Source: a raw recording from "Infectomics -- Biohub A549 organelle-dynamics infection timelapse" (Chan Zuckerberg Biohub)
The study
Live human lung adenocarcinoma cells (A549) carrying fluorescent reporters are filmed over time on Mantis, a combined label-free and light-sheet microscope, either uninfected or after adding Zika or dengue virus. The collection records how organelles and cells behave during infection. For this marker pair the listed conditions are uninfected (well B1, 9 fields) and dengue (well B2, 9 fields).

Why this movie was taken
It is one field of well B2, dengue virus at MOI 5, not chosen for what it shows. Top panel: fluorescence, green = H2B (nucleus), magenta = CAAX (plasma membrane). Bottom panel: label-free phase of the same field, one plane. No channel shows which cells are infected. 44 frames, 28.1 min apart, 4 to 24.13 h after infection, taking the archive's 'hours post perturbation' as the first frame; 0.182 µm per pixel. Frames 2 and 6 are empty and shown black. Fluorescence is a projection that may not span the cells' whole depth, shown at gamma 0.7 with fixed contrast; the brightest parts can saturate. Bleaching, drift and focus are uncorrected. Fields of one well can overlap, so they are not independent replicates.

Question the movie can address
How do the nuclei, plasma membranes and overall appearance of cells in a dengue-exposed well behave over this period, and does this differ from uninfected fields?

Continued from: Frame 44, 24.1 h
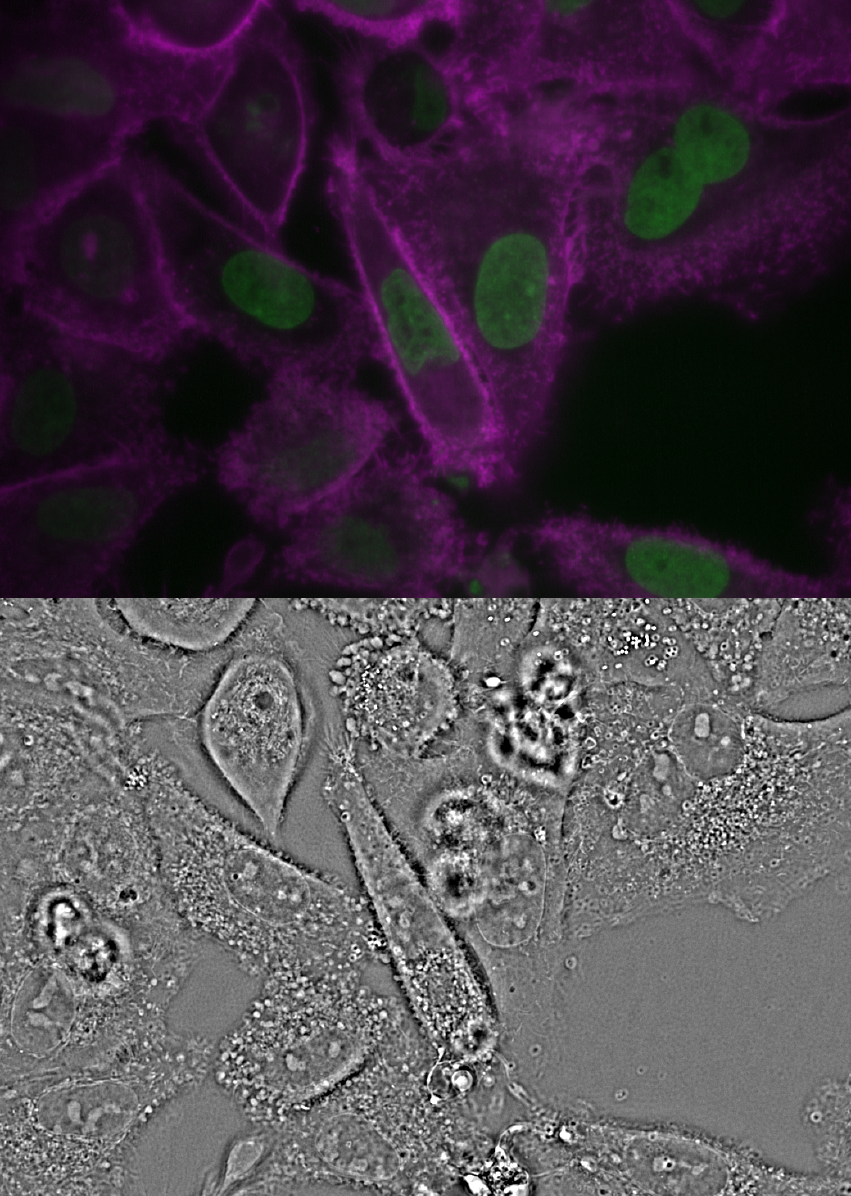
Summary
A549 cells form a loose epithelial layer in which protrusion, actomyosin contraction and cell contacts shape movement, while mitosis adds cells and death opens space. At 4 h the cells were well spread, with mostly smooth interphase nuclei. Between about 5 and 16 h, five cells divided and two more, at the top edge, almost certainly did. The clearest rounded, split and began respreading within about an hour, so the mitotic machinery worked without obvious delay. The smooth-nucleus cell crossed the upper group, ran along the top edge until 13.8 h and was probably the cell that rounded there at 14.3 h and split by 14.8 h.

Four probable apoptotic deaths followed. The broad-lamella cell collapsed between 16.2 and 16.6 h; another corpse entered from the left by 17.6-18.0 h; two more cells died around 18.5-19.0 and 20.9 h. Blebbing and H2B beads fit cortical contraction and nuclear fragmentation. Neighbours covered much of the first vacated spaces, but a later retreat briefly broke contact. Survivors remained motile and attached at 24.1 h, and a cell at the top edge rounded and respread at 22.7-23.7 h, probably another mitosis.

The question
The movie answers the question partly. In this dengue-exposed field most divisions come early (5.4-6.8, 8.2-10.6 and 14.3-16.2 h, with one probable at 22.7-23.7 h), clear deaths come only late (16.6-20.9 h), and membranes keep remodelling throughout. Surviving cells mostly keep smooth nuclei, so no shared nuclear change appears.

Three uninfected fields give a comparison. Their cells also divide, including at 17-22 h, and keep similar nuclei and membranes, but none shows the large blebbed, bead-filled corpses; one contains a single shrunken, H2B-rich body at 23.2 h. Two other fields of the dengue well gain such corpses from about 16.5 h. H2B and CAAX dim by a similar range in both conditions, so dimming is not a dengue signature. Late apoptosis is therefore the visible difference, but with one well per condition and no infection marker it cannot be firmly assigned to the virus, and small fields cannot give reliable rates.

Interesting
First, deaths begin after about 16 h in all three dengue fields examined. Viral stress on infected cells could trigger apoptosis, although in another A549 study with dengue the stress mark phospho-eIF2α was first reported at 24 h [PMC2045667]; a well-specific culture problem could also act. Crowding or light alone is less likely, because uninfected cells filmed the same way rarely die. I am confident of the sequence, but not its cause. Repeat wells, inactivated virus, a caspase reporter and final dengue NS3 or E staining would test it.

Second, the fully visible multilobed cell stays attached for 20 h without dividing, but becomes a narrow, tapered cell by 24.1 h. Lobed nuclei also occur in uninfected fields, so this probably reflects an earlier mitotic fault rather than virus. It may be arrested through p53, which A549 cells activate after failed cytokinesis [PMC5287111]. Persistence is clear; arrest is a guess. DNA content, p21 staining and longer tracking would test it.

Third, the bright-nucleus cell carries the first corpse through repeated reversals until 24.1 h. Adhesion or partial engulfment could explain this, and engulfed infected debris might expose the carrier to virus. Joint movement is well supported; uptake is uncertain. Three-dimensional membrane imaging, phosphatidylserine and phagosome markers, and viral staining would separate these possibilities.

